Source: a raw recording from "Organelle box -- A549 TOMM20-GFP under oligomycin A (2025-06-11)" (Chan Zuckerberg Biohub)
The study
Live, uninfected A549 human lung adenocarcinoma cells, endogenously GFP-tagged at TOMM20 (mitochondrial outer membrane), were given oligomycin A (0.5 or 5 µM), which blocks mitochondrial ATP synthase, or the vehicle DMSO, 3 h or 21 h before the first frame. Each of the six conditions has one well with nine fields; fields of one well may overlap and are not independent replicates.

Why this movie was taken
It is one field of the 0.5 µM, 21 h condition, not chosen for what it shows. Top left, TOMM20-GFP; top right, brightfield, one plane; bottom left, nuclear stain; bottom right, merge (GFP green, nuclei magenta). Spinning-disk confocal, 0.349 µm per pixel. Only 3 frames, at 21, 22 and 23 h after treatment, so cells can move, divide or detach unseen between them. GFP is a maximum projection that may not span the cells' whole depth. Fluorescence is reduced in size and shown at fixed contrast with gamma 0.7; the brightest parts can saturate. Bleaching, drift and focus are uncorrected. Machine-predicted channels are not shown.

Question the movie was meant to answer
The record states none; a reasonable one is what the mitochondria, nuclei and cell shape look like 21 to 23 h after 0.5 µM oligomycin A, and whether they change between frames.

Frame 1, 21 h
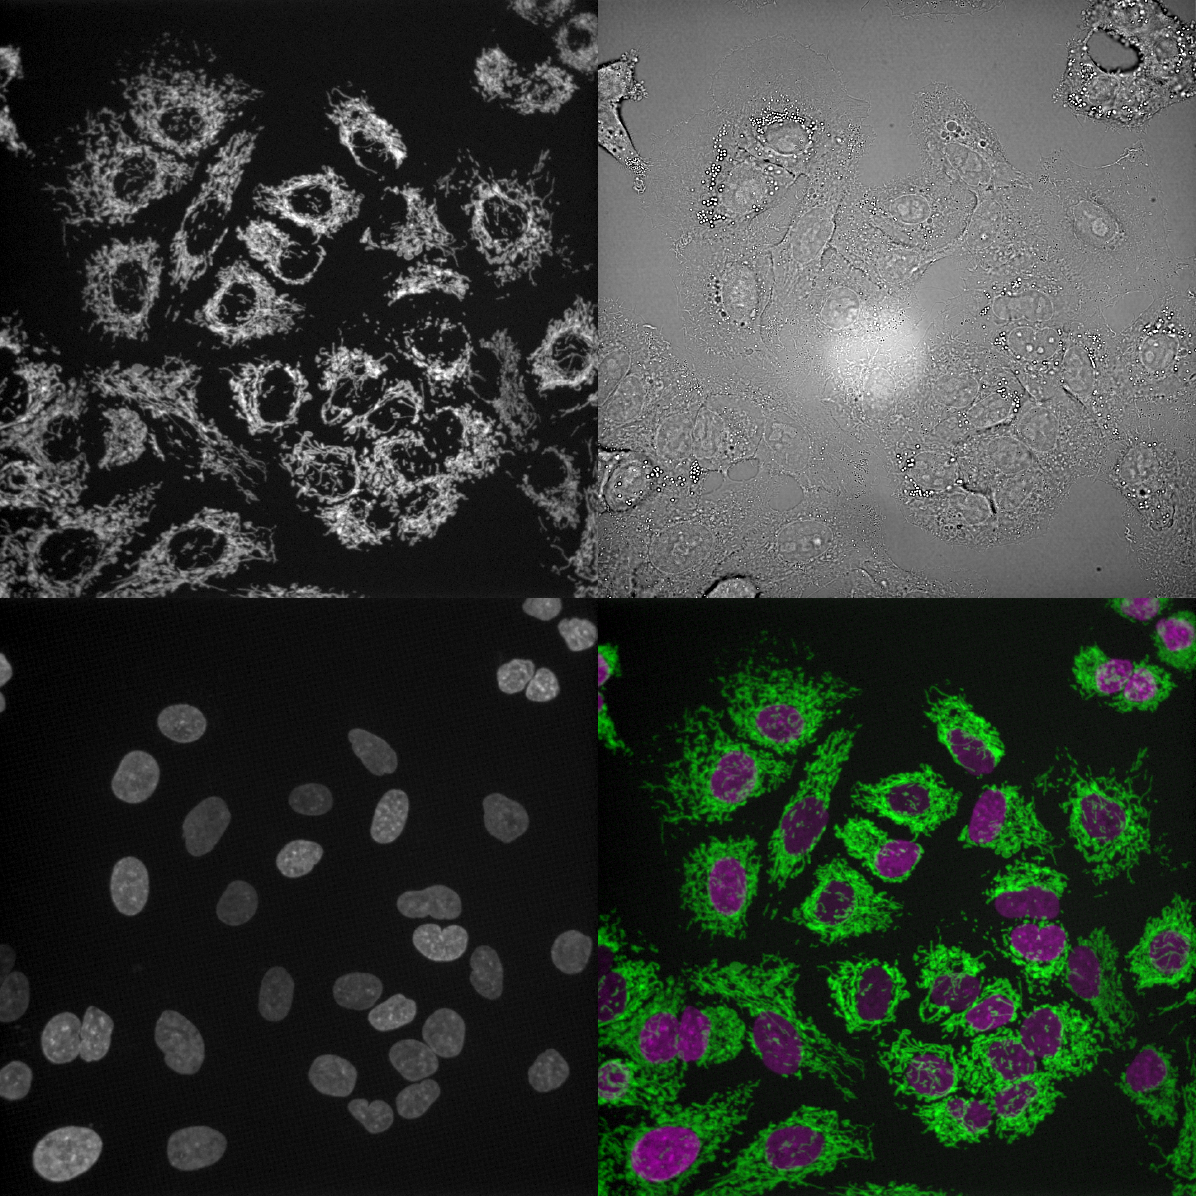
These A549 lung carcinoma cells normally make ATP by glycolysis and by mitochondrial ATP synthase, which is driven by the proton gradient that respiration builds across the inner membrane. Oligomycin A blocks the synthase's proton path, so in other work respiration slows, membrane potential tends to rise, and glycolysis takes up the load. TOMM20, a protein-import receptor, marks the outer membrane; it shows where mitochondria are and how they are shaped, but not their potential or ATP output. The experiment asks what shape and distribution the organelles keep after a day without that enzyme.

At 21 h most cells are still attached and spread, and their mitochondria have not collapsed into uniform fragments. Tubules crowd around each nucleus and thin out toward the periphery, where short rods and isolated pieces lie among longer threads, so fusion and transport probably continue. A few cells also hold rounded, ring-like mitochondria among the tubules, possibly swollen ones. Threads that seem to cross nuclei probably lie above or below them in the projection.

The nuclei look interphase, with no clear mitotic figures; several are indented or lobed. Some cells hold clusters of refractile granules, possibly lipid droplets or vacuoles, and a compact group at the upper right edge is less spread. A DMSO field of the same age is also mostly spread, tubular and interphase, so a day in 0.5 µM oligomycin has left no gross change in network shape that one field per condition would reveal.

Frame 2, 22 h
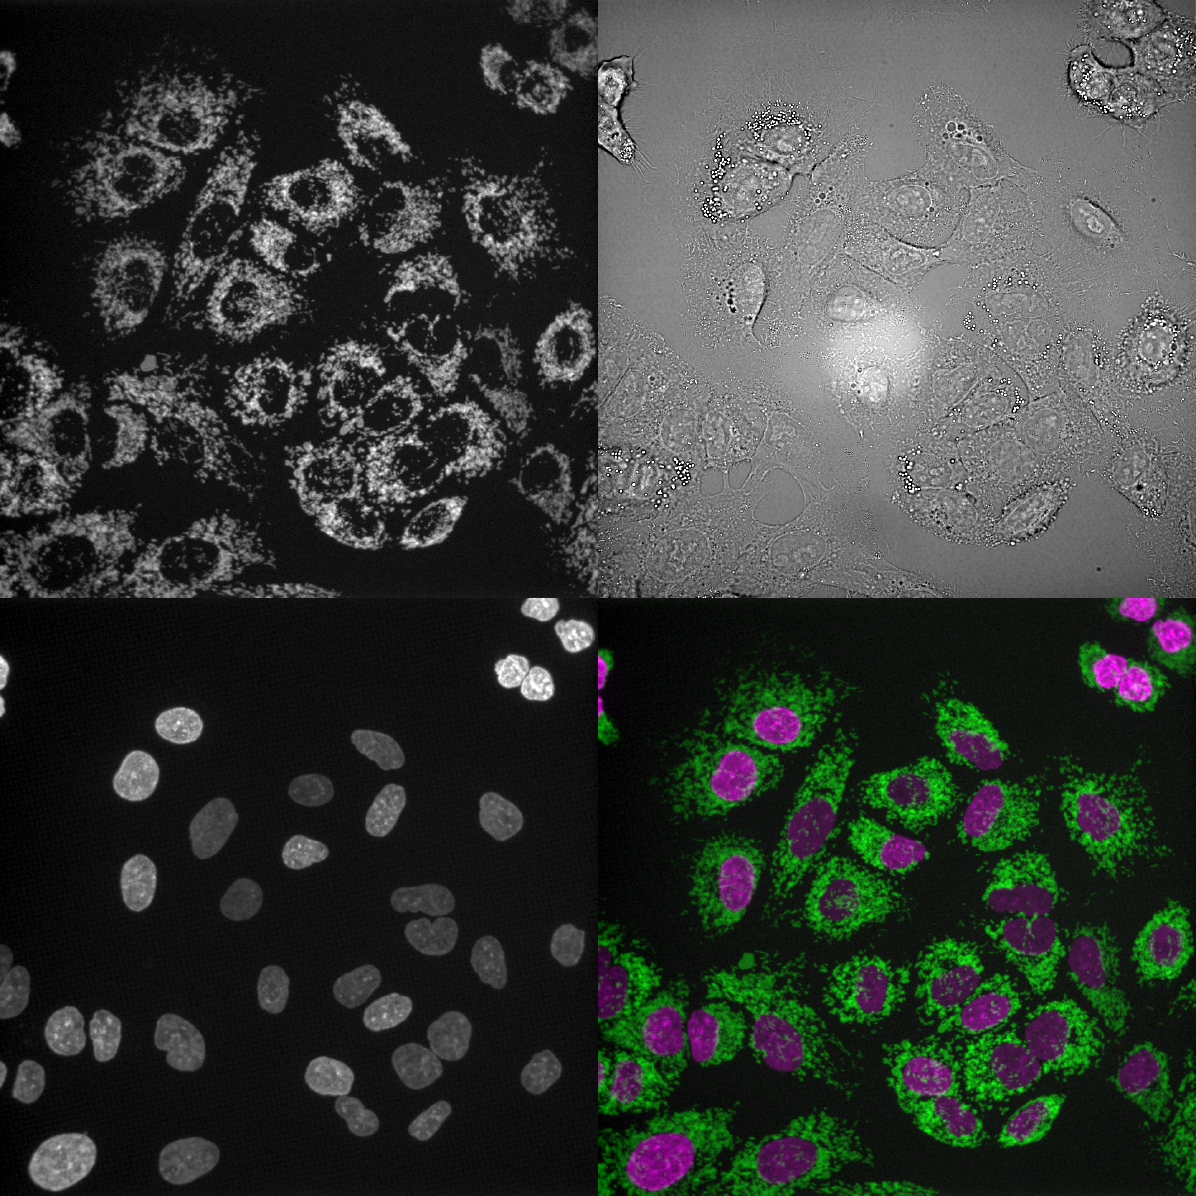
Within this hour the mitochondrial network breaks up in most cells. Long TOMM20-marked tubules give way to short rods and dots, still gathered around the nuclei, so the balance has probably shifted from fusion toward fission. Connected stretches become on average less than half as long, with no measurable loss of sharpness and only modest fading, so the break-up is not a focus effect; a few elongated cells keep some threads.

Oligomycin is not needed for this. DMSO cells, whether 3 h or 21 h into vehicle, also lose their longer tubules between first and second frames, though perhaps less sharply. The change follows time under observation rather than time in drug, so light, the nuclear dye or conditions on the stage are the likelier triggers, and oligomycin may at most deepen it. Known routes are DRP1 scission, which AMPK promotes through MFF under energy stress (PMC11451547), and OMA1, which joins DRP1 in breaking up the network when membrane potential is lost (PMC5346411); neither is measured here.

Most cells stay attached, but retraction begins: one at the lower edge of the central cluster becomes spindle-shaped, one at the right edge draws in, and cells at the left edge and in the compact upper-right group show fine fibres at their margins. Nuclear stain rises unevenly, two- to nearly threefold in the compact group and the upper-left pair but only about a fifth in the typical nucleus, and it falls in two neighbouring lobed nuclei. Nuclear area drops only about 5%, so uptake or retention of dye explains this better than compaction. No mitotic figures or clearly fragmented nuclei appear.

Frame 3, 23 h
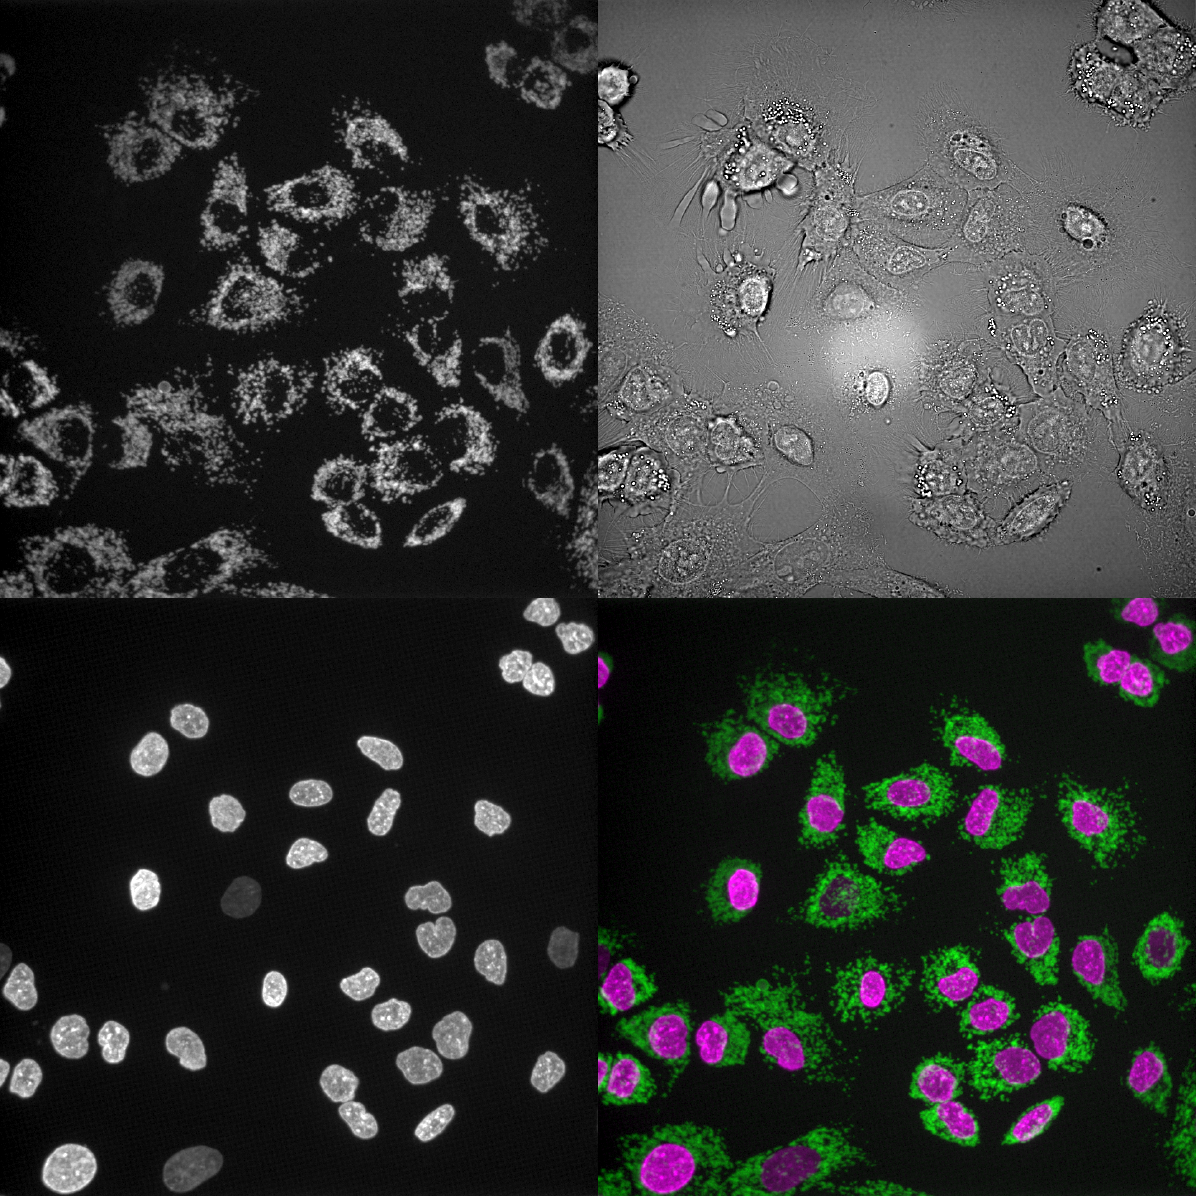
Many cells are now pulling in and look acutely injured, while others stay flat. The elongated cell below the upper-left pair has shortened, neighbours leave retraction fibres, a left-edge cell has rounded up, and one of that pair carries large, clear, organelle-free lobes, some on tapering stalks. These are probably blebs, or swollen remnants of the margin it has withdrawn.

Nuclei shrink as their stain rises, most strongly this hour in that shortened cell, whose nucleus halves in area. The typical nucleus loses about a fifth of its area, but its stain rises roughly 2.7-fold and the total per nucleus also climbs, so compaction is the smaller part and extra dye, from failing efflux or a leakier membrane, probably the larger. A few nuclei stay dim. Two, near the centre and at the lower edge, keep nearly their former size in spread cells; a third, at the right edge, sits in a contracted cell and has shrunk by about a quarter since 21 h. Contraction and shrinkage therefore do not by themselves brighten a nucleus.

Mitochondria are now mostly dots, and in some cells clear rings about 2 µm across, as swollen mitochondria would look. TOMM20 is hazier in several shrunken cells, but overall fading is similar with DMSO, so bleaching or thicker cells may account for it.

DMSO cells also retract, round up and shrink their nuclei between their second and third frames, and some bleb in the 3 h well, so oligomycin alone cannot be blamed. The stain rise is smaller there, about 1.1- to 1.2-fold over this hour, leaving open an added drug effect that one field per well cannot settle. Nuclei have not fragmented, and whether these cells die is unresolved.

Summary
A549 cells share ATP production between glycolysis and mitochondria, whose outer-membrane network is continually remodelled by fusion and fission. Oligomycin A blocks ATP synthase, so known biology predicts greater reliance on glycolysis. TOMM20 reports the network's form, not its energy state.

At 21 h most cells are spread, with tubules around interphase-looking nuclei and rods and threads toward the periphery, much as in a DMSO field of the same age. By 22 h the network has broken into short rods and dots in most cells, while most cells remain attached and retraction is only beginning at some margins. Nuclear stain rises first in the compact upper-right group and the upper-left pair.

By 23 h many cells have retracted, leaving fibres; one of the upper-left pair has large clear lobes, and most nuclei are smaller and much brighter. A few remain dim. DMSO cells fragment their mitochondria and retract over the same frames, whether treated for 3 h or 21 h, so the sequence is probably stress from light, dye or stage conditions, on which oligomycin may add. Death is not established, and no clear mitosis or nuclear fragmentation is visible.

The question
The movie partly answers it. The state is not stable: mitochondria are largely tubular at 21 h, fragmented at 22 h, and mostly punctate, some ring-like, at 23 h. Cell shape changes modestly by 22 h, then many cells retract by 23 h, when nuclear shrinkage and brightening are widespread. The loss of threads is not a focus effect, because sharpness barely changes.

The changes cannot be credited to oligomycin, since DMSO fields show the same direction of change. The clearest excess is nuclear stain: from first to last frame it rises about threefold in the typical nucleus here and in a second field of this well, against about 1.3- to 1.6-fold with DMSO. It is about twofold after 3 h in 0.5 µM or 21 h in 5 µM, so it does not simply follow dose. With one well per condition, staining differences between wells could explain it. Unilluminated and dye-free wells imaged only at the end would separate drug from imaging stress.

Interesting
1. Mitochondrial fragmentation precedes most retraction, and the central cell whose nucleus stays dim also has fragmented mitochondria. Fragmentation may be an early stress response rather than a consequence of shrinkage, and its appearance in DMSO shows that blocking ATP synthase is not required. I am fairly confident of the order, not of causation. Minute-scale imaging with DRP1 or OMA1 loss, at graded light doses, would test it.

2. At 23 h most nuclei are bright but a few stay dim, including one in a contracted cell. Typical stain nearly triples in the last hour while nuclear area falls by only about a fifth, so compaction is probably the smaller part. Cells may cross a threshold at which dye export fails or membranes leak. If the dye is Hoechst-like, ABCG2 exports it (PMC5381900), and blocking ATP production by glycolysis can disable such pumps (PMC3206937), so ATP shortage under oligomycin could exaggerate a shared stress. That is a guess; an impermeant dye, an ABCG2 inhibitor and an ATP sensor would test it.

3. In the cell left of the central cluster, the nucleus shrinks to roughly half its projected area by 23 h while mitochondrial dots remain widely distributed. Nuclear shrinkage may therefore not require collapse of the mitochondrial territory. Confidence is moderate, because the nucleus could have rounded up and become taller without losing volume. Three-dimensional imaging with membrane and lamin markers, plus osmotic controls, would test this.

